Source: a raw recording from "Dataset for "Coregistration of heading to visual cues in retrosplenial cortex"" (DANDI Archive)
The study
Awake mice are head-fixed under a two-photon microscope in a round, air-floated chamber with visual cues on its wall. Calcium activity is imaged through a cranial window in posterior dysgranular retrosplenial cortex, in local neurons or incoming axons, to ask how this cortex relates the sense of heading to visual landmarks.

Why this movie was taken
It is one of many recordings, not chosen for what it shows. Here a motor turns wall and floor around female mouse SKKS091 (TITL-GCaMP6s, Slc17a7-Cre), with the first of two wall-cue sets that were swapped between recordings. It comes from the first rotation block, lit according to the protocol. Excitatory neurons express GCaMP6s, brighter when calcium rises with firing. Single fluorescence panel, 1.63 µm per pixel, field about 780 µm. The 150 frames span 0 to 59.6 s, each averaging four raw frames (0.4 s), timed at the paper's 10 frames/s (the file states about 20). Heading relative to the chamber is 92° at 0 s; full turns end at 17.6, 34.9 and 52.2 s. Cue positions are not recorded. Sideways motion is corrected, but focus shifts and bleaching are not; contrast is fixed, smoothing 0.7 px. The clip is a short excerpt of the recording, and the picture may be rotated or mirrored.

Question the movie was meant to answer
Does the fluorescence of individual neurons change as the chamber turns, and does any change relate to heading across repeated turns?

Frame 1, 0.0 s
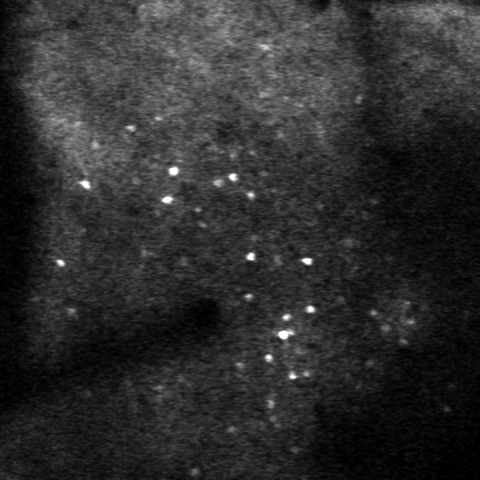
Excitatory neurons of posterior dysgranular retrosplenial cortex are the actors here, each reporting its firing through GCaMP6s, which brightens as calcium enters during spikes and takes a second or more to fade. In other work, this cortex receives visual input as well as head-direction signals from the thalamus, and some of its cells fire at particular headings or when landmarks occupy particular positions. Because the mouse is head-fixed while a motor turns wall and floor, the visual scene sweeps past without matching vestibular input from head rotation. A heading-related cell should therefore brighten at a similar chamber angle on each turn, whereas activity driven by arousal or movement need not.

At 92°, about fifteen compact, soma-sized cells stand out, with fainter ones among them, over a diffuse haze probably from the calcium-dependent glow of dendrites, axons and out-of-focus cells. Most excitatory neurons are presumably near baseline and lost in this haze. The dark bands are probably shadows of overlying blood vessels, where activity would be underestimated. One frame cannot show whether the bright cells are firing now or simply hold a lot of indicator or resting calcium; cells that dim and brighten again will be the informative ones.

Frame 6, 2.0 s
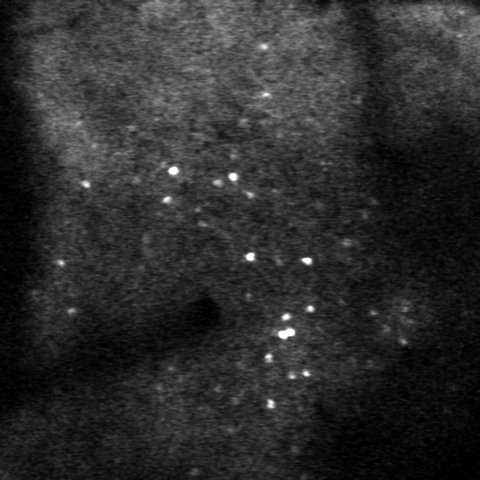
Individual excitatory neurons are changing their firing independently while the chamber turns through roughly 40°, judging from the turn times. The close neighbour of the brightest cell in the lower cluster climbs from faint at 0.4 s to nearly matching it by 1.2 s, and stays high. A neuron at the bottom of that cluster brightens by 0.8 s, one in the hazy upper region emerges more gradually, and the second bright soma of the upper row dims before jumping back at 2.0 s. Such rises probably reflect bursts of spikes, with calcium entering faster than it is cleared.

The two bright neurons along the left margin hold for nearly a second and then fade, as do several others, at a pace that fits GCaMP6s decay after firing has slowed. So at least some cells that were bright at the start had probably been active just before. Simultaneous rises and falls among intermingled cells argue against a shared arousal signal or a uniform focus shift as the only cause. Whether any of this follows heading must wait for the same angles on later turns.

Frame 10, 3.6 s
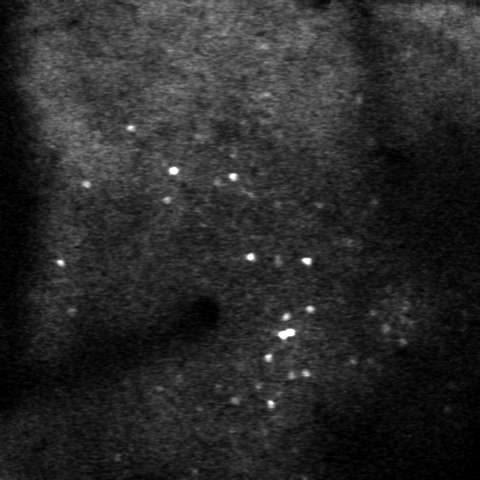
Some excitatory neurons are falling quiet as others begin firing, while the chamber turns through roughly another 33°, so the active set is changing within part of one turn. A neuron at the edge of the upper-left haze climbs from barely visible at 2.4 s to bright by 3.2 s and stays up, probably after a burst of spikes. The lower of the left-margin neurons that stand out also recovers by 3.2 s, as if firing resumed.

Meanwhile the two neurons in the upper haze fade almost to background, which makes the gradual rise noted there a brief calcium transient rather than a lasting high baseline. The neuron below the brightest upper cell drops abruptly by 2.8 s. The haze itself loses nearly a tenth of its brightness, so a modest shared fall in surrounding activity probably underlies part of this.

The brightest somata and the close pair barely change. They may fire steadily or hold high resting calcium or indicator, and display saturation could hide modest changes. The staggered timing would suit different preferred headings, but spontaneous activity could produce it equally well.

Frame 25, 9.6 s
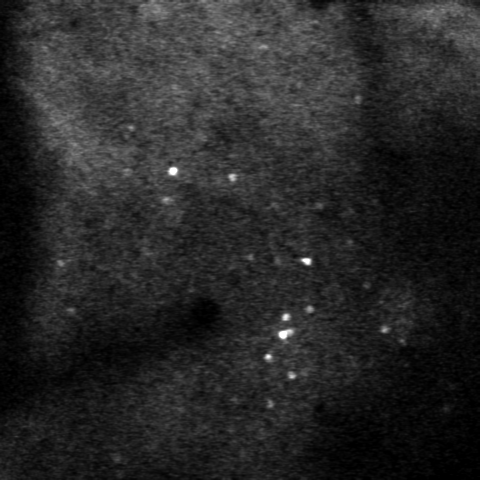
Many of the excitatory neurons that were bright are winding down their firing as the chamber turns through roughly 125°, leaving a smaller active set. The cell left of the steady mid-field soma dims by 4.8 s and is nearly lost by 9 s; several in the lower cluster also fade, and so do both left-margin neurons, the lower one only after flaring again near 5 s. Declines lasting several seconds suggest that firing tapered off, with GCaMP6s decay adding a lag.

The dimmer member of the close pair now fades while its partner stays bright, so its earlier plateau was a multi-second response, not steady firing as I had allowed. The neuron at the edge of the upper-left haze dims and flares again more than once, probably in repeated bursts, while one in the right-hand group jumps to bright by 8.4 s.

Falling arousal could explain the shared decline, but not these opposing rises. If heading drives the cells lit near 3.6 s, they should brighten again around 21 s.

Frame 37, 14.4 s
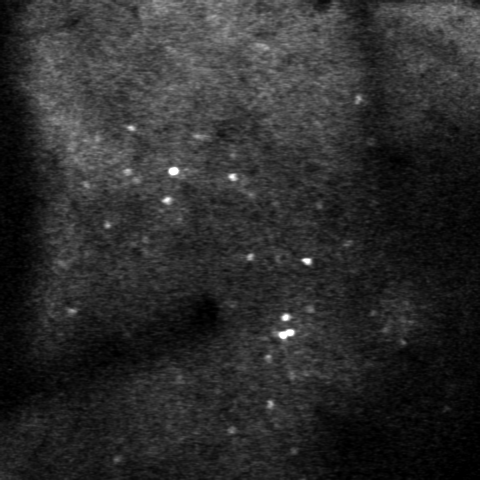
A different set of excitatory neurons is being recruited as the chamber turns through another 100° or so, partly reversing the earlier wind-down. The dimmer member of the close pair jumps back between 13.2 and 14.4 s. Its first rise came near 1 s, at a different chamber angle, so a single narrow heading preference does not easily explain this cell. If it follows heading, it should be faint again just before 18 s.

The neuron below the brightest upper cell flickers at 10.4 s, then stays up from 12.0 s, suggesting a brief burst followed by renewed firing. Left of the brightest upper cell, a neuron that was dark at the start climbs slowly and is clearly lit from about 11 s. A cell farther toward the left margin flares at 13.6 s, and one at the bottom of the lower cluster brightens modestly.

Meanwhile two other lower-cluster cells and the right-hand neuron that lit near 8.4 s fade, as calcium clears after firing. The haze rises by about a tenth, so part of the recruitment may be shared, but these opposing falls argue against a uniform arousal or focus change. No angle has yet been revisited.

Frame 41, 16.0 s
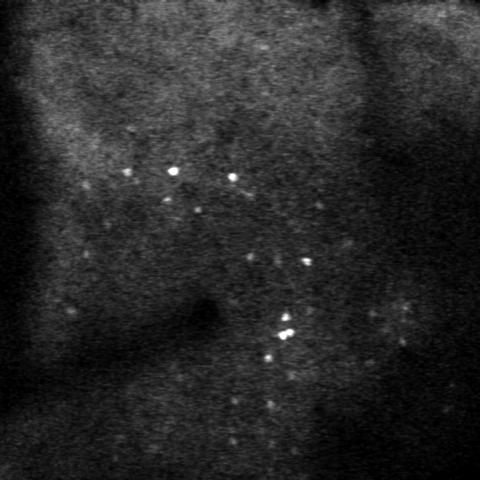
Excitatory neurons keep trading activity as the chamber turns through roughly another 33°, nearly completing its first turn. Left of the brightest upper cell, the neuron lit since about 11 s dips and then flares again from 15.6 s, while the cell on that soma's other side brightens more gradually. A previously hidden neuron between and below them emerges at 15.2 s, and one just below the close pair strengthens at about the same time and stays bright. These rises probably report new spike bursts.

The neuron below the brightest upper cell fades over the same interval, as do one higher up and one farther toward the left margin. Such declines, spread over 1–2 s, fit calcium clearing after firing slows. A thin streak beside the gradually brightening neuron may be an active dendrite, though its parent cell is uncertain.

The dimmer member of the close pair remains bright, so its heading test is still ahead. If heading drives the newly recruited cells, they should brighten again near 32–33 s.

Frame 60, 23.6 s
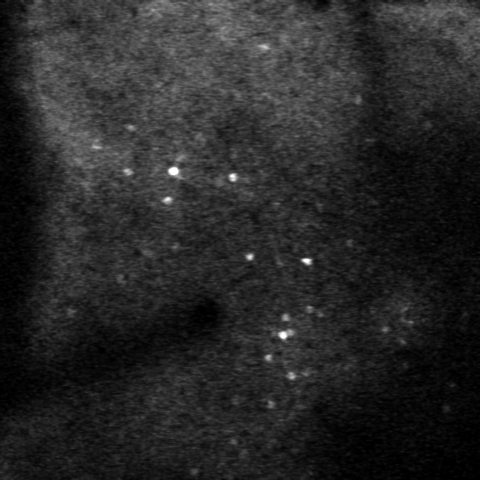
Excitatory neurons begin revisiting angles from the first turn, and a few repeat part of their earlier activity. The cell left of the steady mid-field soma brightens from 17.2 s, peaks near 20 s and then weakens, resembling its first-turn fade, though later and more slowly. The neuron below the brightest upper cell jumps up at 16.4 s and weakens slightly from about 22 s; on the first turn it dropped much further, and roughly 35° earlier in the turn, and it had fired from 12.0 s too. The upper of the two left-margin neurons, bright at the start of the movie, flares briefly at 20.0 s, about 50° past that first angle, and fades by 21.2 s.

The dimmer member of the close pair fails its test: it is still bright at 17.2 and 18.4 s, where heading tuning predicted faintness, and fades only by 21.2 s. Its firing probably depends at least partly on something other than chamber angle.

A neuron high in the haze brightens by about 22 s while others dim, again arguing against a global change. One repeat cannot separate heading tuning from slow spontaneous cycles.

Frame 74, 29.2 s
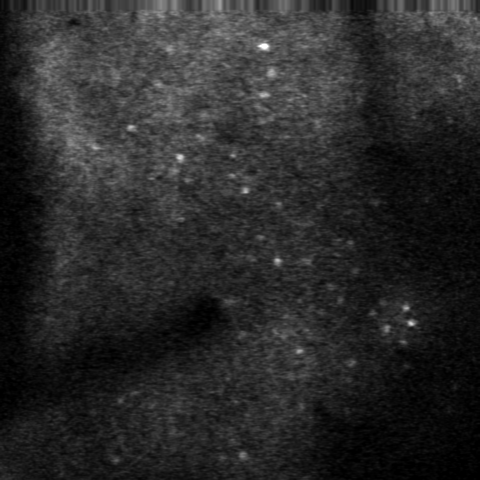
Until 28.4 s, excitatory neurons keep exchanging activity; then the imaged tissue probably shifts in depth, so most changes at 29.2 s should not be read as firing. The steady mid-field soma, the close pair and the brightest upper cell all dim drastically or vanish within 0.8 s, too fast for GCaMP6s decay, while unfamiliar somata appear and the padded edge shows a sideways correction of about 13 µm. A movement by the mouse could have displaced the brain.

Before this, the neuron below the brightest upper cell is bright from 24.0 to about 27 s and fades by 28.4 s, unlike its firing on the first turn. The cell to the left of the brightest upper soma, which had flared at 16.0 s, peaks near 26.4 s, well before its predicted 32–33 s. Both weaken simple heading tuning. A soma just above the brightest upper cell brightens steadily to 28.4 s. A right-hand-group neuron brightens at 26.4 s, close to the angle of the 8.4 s rise. From about 27 s the brightest upper cell and the brighter member of the close pair weaken while the steady mid-field soma holds; falling activity or the first stage of the drift could explain that.

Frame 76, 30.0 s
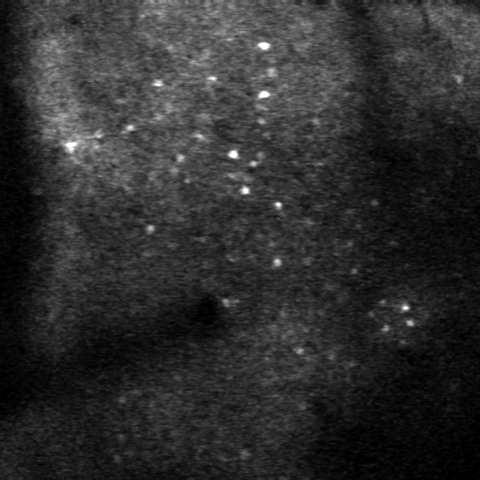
The cortex is probably still moving in depth relative to the imaging plane, so different excitatory neurons are being sampled as the chamber turns only about 17°. The upper-left neurons show this best: one barely visible at 29.2 s and a neighbour nearby are brightest at 29.6 s, then dim by 30.0 s, faster than GCaMP6s usually clears. Such brief peaks fit somata passing through focus.

Other neurons brighten progressively, including one in the central group and the second bright soma down in the upper haze. The haze also rises by about a tenth, so new spiking may be adding to these rises, although a different depth could look brighter too. At the left margin, a bright, angular cell body emerges with a thin process, perhaps a dendrite now lying in the plane, though chance alignment is possible.

The topmost bright soma and much of the right-hand group persist, so the whole field is not being replaced. The sideways offset has eased by 29.6 s, but that does not establish that the original depth has returned; heading comparisons across this interruption remain insecure.

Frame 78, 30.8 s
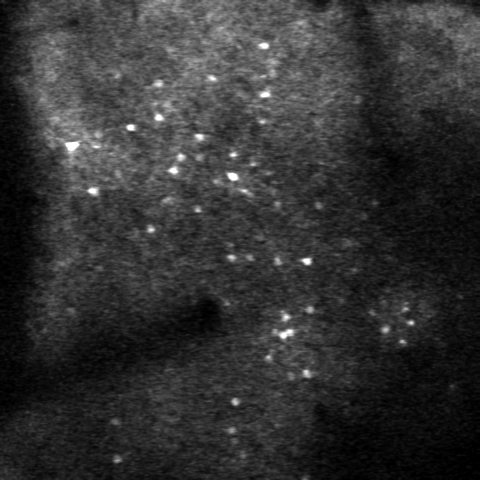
The cortex probably moves again and then returns close to its original depth as the chamber turns another 17° or so, while shared activity climbs. At 30.4 s, with a second sideways correction, the neurons of the displaced plane still dominate, and several upper-left somata disappear while a central group brightens. By 30.8 s the steady mid-field soma, the close pair, much of the lower cluster and the brightest upper cell have all reappeared within one 0.4 s step. So many familiar neurons returning together fits refocusing far better than a coordinated burst, and it supports reading their loss at 29.2 s as movement rather than silence.

Refocusing is not the whole story: the haze is now more than a quarter brighter than before the movement, even at the recovered depth, and several somata are lit that were dark in this plane earlier. Rising calcium in dendrites, axons and cells is the likelier cause, perhaps tied to the movement or arousal.

The angular left-margin neuron is brightest now, and its thin process breaks into faint fragments. Beside the second bright upper soma, a round cell of the displaced plane gives way to the narrow streak seen there earlier. Heading comparisons can resume only cautiously.

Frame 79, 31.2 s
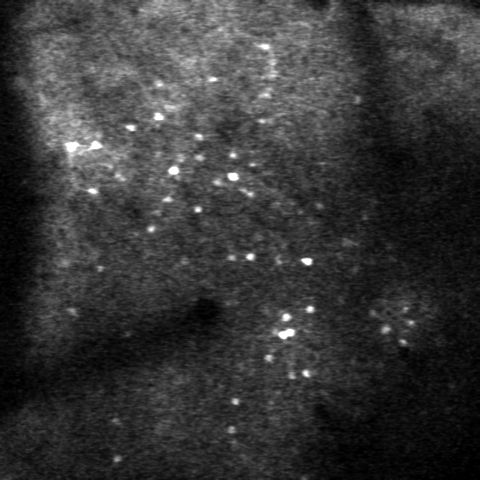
Shared activity in this cortex is probably peaking as the chamber turns only about 8°. The haze is now about 40% brighter than before the movement, across the whole field, although the fine texture of the tissue again matches the earlier plane. That fits many dendrites, axons and somata filling with calcium better than a depth change. Selected cells brighten rather than all, which argues against a simple gain change.

A second angular neuron beside the one at the left margin, just a sliver at 30.8 s, becomes fully bright, and thin processes bridge the gap between them. A beaded neurite also appears beside the two upper-haze somata. These are probably active dendrites lying in the plane; their overlap does not show that the cells are connected. The lower upper-haze soma fades, as expected of a cell belonging to the displaced plane.

The cell left of the steady mid-field soma gains most and is far brighter than before the movement, although it was dim at this angle on the first turn. The close pair and the cell above and right of it also gain. The last of the refocusing may contribute, but a burst tied to movement or arousal, rather than heading, is the simplest reading. The mouse's behaviour is not shown.

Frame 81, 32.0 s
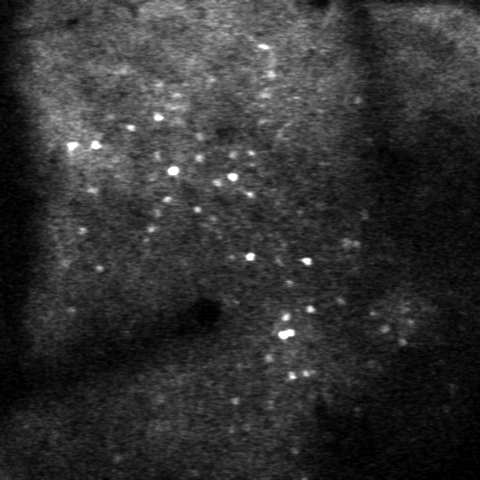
The shared burst is probably subsiding as the chamber turns about 17°. The haze loses about a third of its rise within 0.8 s, a pace that fits GCaMP6s decay, while the tissue texture keeps its match to the earlier plane. The thin processes between the two angular left-margin neurons vanish by 32.0 s while both somata stay bright, and the beaded neurite in the upper haze breaks up. Dendritic calcium clearing sooner than somatic calcium would explain this; a slight slip in depth remains possible. Several somata, including a cell below that angular pair and three near the bottom of the field, dim together.

The steady mid-field soma, its left neighbour, the close pair and the brightest upper cells hold through both steps. Others are still being recruited: a neuron below the angular pair near the left margin and one right of the central group brighten, and at the bottom of the lower cluster one neuron brightens while its neighbour dims, so spiking has not simply stopped.

The dimmer member of the close pair is bright here, as at the matching angle near 14.7 s, but the shared burst and its earlier mismatch argue against heading alone.

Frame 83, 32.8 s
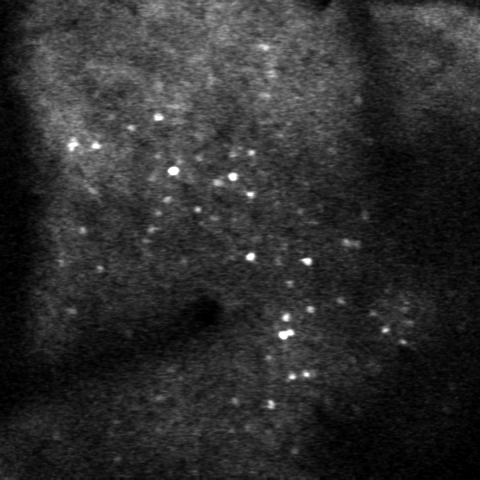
A neuron at the bottom of the lower cluster probably fires a fresh spike burst as the chamber turns about 17°, while the shared burst keeps subsiding. It is still faint at 32.0 s and bright by 32.8 s, while the close pair and other neighbours barely change, so calcium entry explains it well. A right-hand-group neuron brightens in the same step. The same lower-cluster cell had been bright from 0.8 to about 4 s and modestly lit near 14.4 and 17.6 s, so its angles do not agree well.

The haze has fallen to about 13% above its earlier level. Across the upper and left regions, where the texture match is steady though slightly looser than before, several cells fade together: a thin process, perhaps a dendrite, links two upper-haze somata at 32.4 s, then fades with them; the left angular neuron becomes lobed, and the soma below that pair gives way to an oblique streak. Calcium clearing after the burst is the likelier cause, with a small residual depth offset possible.

Left of the brightest upper cell, the neuron that flared at 16.0 s is dark, so it fails its 32–33 s heading test.

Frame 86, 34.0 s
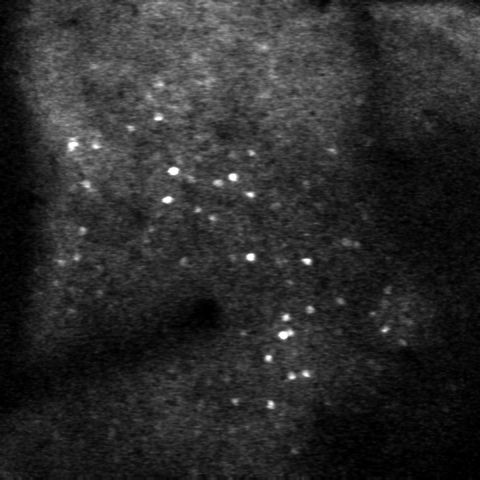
Two excitatory neurons probably fire fresh bursts as the chamber turns about 25°, and both offer partial support for heading. The neuron below the brightest upper cell climbs from dim at 32.8 s to bright by 33.6–34.0 s. It also jumped up at 16.4 s, at a similar angle, though it had additional activity around 12–15 s and 24–26 s, so angle alone cannot explain it. If the early-turn response repeats, it should dim around 38 s.

A neuron below the close pair brightens from 33.2 s and is strong by 33.6 s. It may be the cell that strengthened near 15.2 s, making this roughly 15–25° later in the turn.

The steady mid-field soma and brightest upper cell hold, so a field-wide focus shift is unlikely to cause these rises. Meanwhile the dimmer member of the close pair and the right angular neuron fade. Below the angular pair, the streak becomes a rounded soma at 33.6 s, at the place of the upper left-margin neuron that was bright at 0 s and flared at 20.0 s. It has probably begun firing again, about 35° before the angle where the movie began.

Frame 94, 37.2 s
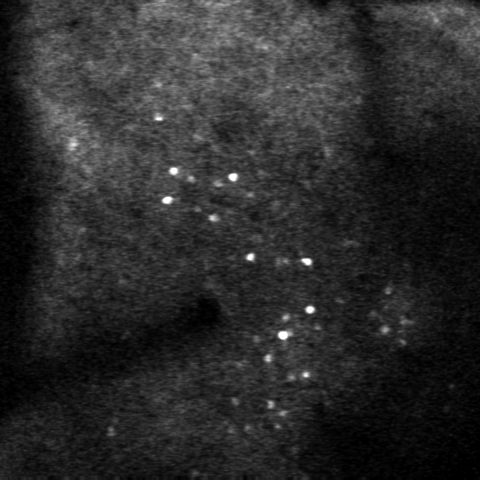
The active set of excitatory neurons narrows as the chamber turns about 67°, passing the start of its third turn. In the left half of the tissue, the right angular neuron fades by 35.2 s, the soma below the pair by about 36 s, and the left angular neuron by 36.8–37.2 s. The tissue texture does not change meanwhile, so these staggered declines fit spiking that tapers while calcium clears, as the after-effect of the burst near 31 s, better than a slow return in depth.

Elsewhere, a cell just right of the brightest upper soma peaks near 35.2–35.6 s and then weakens, a probable brief burst; it was dark in the earlier turns. The neuron above and right of the close pair climbs through the interval and is brightest by 36.8–37.2 s, presumably firing more, while the one just above the pair fades after about 35 s.

The dimmer member of the close pair fades from about 36 s and is nearly lost by 37.2 s, yet was bright at matching angles near 2.3 and 19.9 s, further evidence against heading alone. The neuron below the brightest upper cell stays bright; its predicted dimming, near 38 s, is not yet due.

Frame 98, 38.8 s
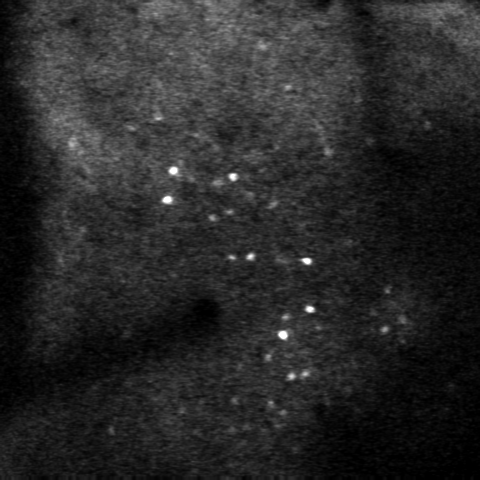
Excitatory neurons keep exchanging activity as the chamber turns about 33°, with new cells probably starting to spike while others clear calcium. The lower-cluster cell beside an already lit neighbour rises from faint to about its match by 38.0 s and stays up. A neuron farther left of the mid-field somata emerges by 38.4 s, and one in the central upper group appears at 37.6 s and persists. Meanwhile a soma in the upper haze fades steadily, and the mid-field cell nearest the newly lit one, the steady soma's left neighbour, weakens. Its decline again begins at a similar angle, offering limited support for heading.

The neuron below the brightest upper cell misses its prediction so far: it stays bright at 38.8 s, past the angle where it dropped on the first turn, though not yet at that of its slight second-turn fall, and display saturation could hide a modest change. A small cell left of the fading haze soma brightens by 38.4 s, but I cannot match it confidently to earlier flares. The brightest somata hold, arguing against a large depth shift.

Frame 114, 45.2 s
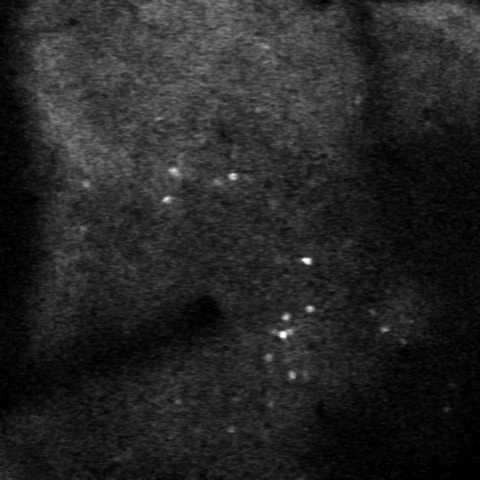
Most excitatory neurons in the active set wind down as the chamber turns through about 133°, echoing the decline at similar angles on the first turn. The steady mid-field soma's left neighbour and the cell beyond it fade stepwise and are nearly lost by 43.2 s, at a pace that fits tapering spikes. The left neighbour has now declined in this part of all three turns, within about 45°, the best heading candidate so far. Yet its onset does not repeat: it was already bright from 31.2 s, at late-turn angles where it was dim on the first turn, so slow cycles or the shared burst could set its timing.

The neuron below the brightest upper cell dims only by 44.0–45.2 s, well past its 38 s prediction. This is nearer its second-turn fade, so its angle is inconsistent. The brightest upper cell weakens too and looks blurred, so a slight local depth shift may contribute.

Opposing changes still argue against a purely shared drop. An upper-haze soma flares at 42.0 s and fades again, the upper left-margin neuron re-emerges by 44.0 s, and in the pair at the bottom of the lower cluster one member dims and recovers by 44.0 s while the other fades.

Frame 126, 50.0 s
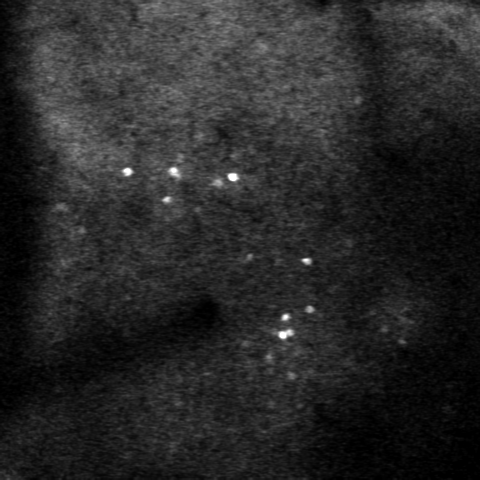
Excitatory neurons begin firing again as the chamber turns through roughly 100°, though the recruitment is selective. Left of the brightest upper cell, a neuron goes from faint at 46.8 s to bright by 47.6 s and stays bright through 50.0 s, which suggests sustained firing. It is the cell that lit from about 11 s, flared at 16.0 s and peaked at 26.4 s, but was dark at 31–35 s, so it has fired at most angles and skipped the end of the second turn. That argues against heading alone.

The dimmer member of the close pair partly recovers by 49.2–50.0 s. It was also bright near 14.4 and 32.0 s, so late-turn activity recurs at similar angles on all three turns, though weaker now, and the second instance fell within the shared burst. Its inconsistent early-turn firing still means angle cannot be the whole explanation. The neuron just above the pair brightens too, and the second bright soma of the upper row strengthens again by 50.0 s.

Meanwhile the lower-cluster bottom cell and a right-hand neuron fade, and a left-side cell peaks near 46.8 s, then dims. These opposing changes within one plane again favour separate spiking over a shared signal.

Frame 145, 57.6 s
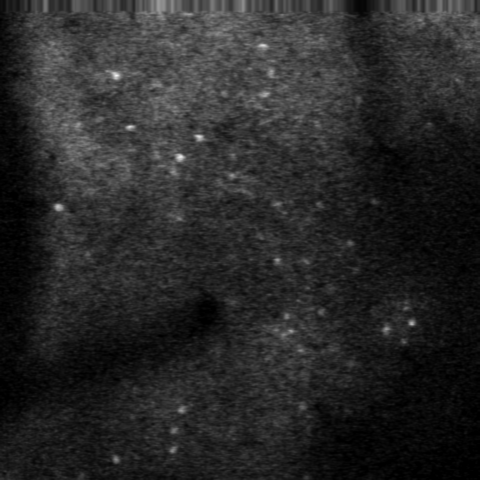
Until 56.4 s, excitatory neurons keep exchanging activity as the chamber passes the end of its third turn and goes about 85° further; then the cortex probably shifts in depth again. The neuron below the brightest upper cell brightens by 52.0 s and fades by 55.2 s. It also stepped up at 16.4 and 33.2 s, within about 35° of this angle, partial support for heading, although how long it stays bright still varies. The upper left-margin neuron lights by 52.4 s and declines by 56.4 s; it was also active near 0, 20.0 and 34 s, loosely around the same angles. A second left-margin neuron and one higher up strengthen as it fades.

The steady mid-field soma's left neighbour stays dark from 52 to 56.4 s, with the plane still stable. It was bright at these angles at the start of all three earlier turns, so it now fails as a heading cell.

By 57.6 s the steady mid-field soma, close pair and upper row dim together or vanish, while somata emerge near the bottom and in the upper haze, alongside a sideways correction of about 15 µm. Refocusing explains this better than collective silencing. The earlier shift came roughly 130° away in the turn, so these displacements look more like movements by the mouse than an angle-locked effect.

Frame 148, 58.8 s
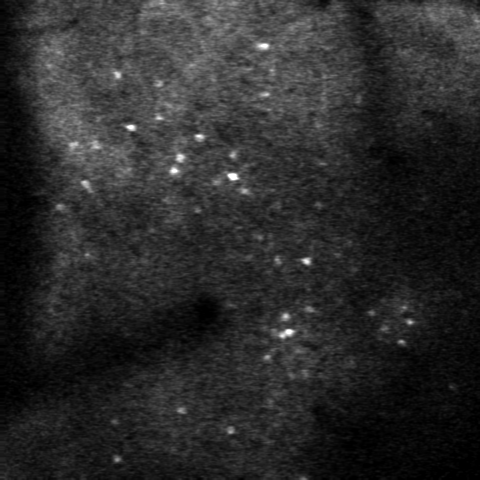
The cortex probably drifts back toward its original depth as the chamber turns about 25°, slowly at first and then in one quick step. The soma just above the brightest upper cell, lit since about 54 s, stays visible throughout, so it must span both depths. The second bright soma of the upper row returns by 58.4 s, when the brightest upper cell is only beginning to recover. By 58.8 s the steady mid-field soma, the close pair and the neuron above it have returned together, the sideways correction has shrunk, and two somata near the bottom have vanished. As around 30.8 s, simultaneous reappearance fits refocusing better than synchronized bursts, and supports reading their disappearance as movement rather than silence.

At the left margin, the upper left-margin neuron reappears as a wedge with a short process while a nearby soma fades, so the plane may not match exactly.

The haze is beginning to brighten slightly, as it did around the first movement. The steady soma's left neighbour stays dim while its partner is bright; it was already dark before this shift, so its dimness is not a fresh heading-locked decline.

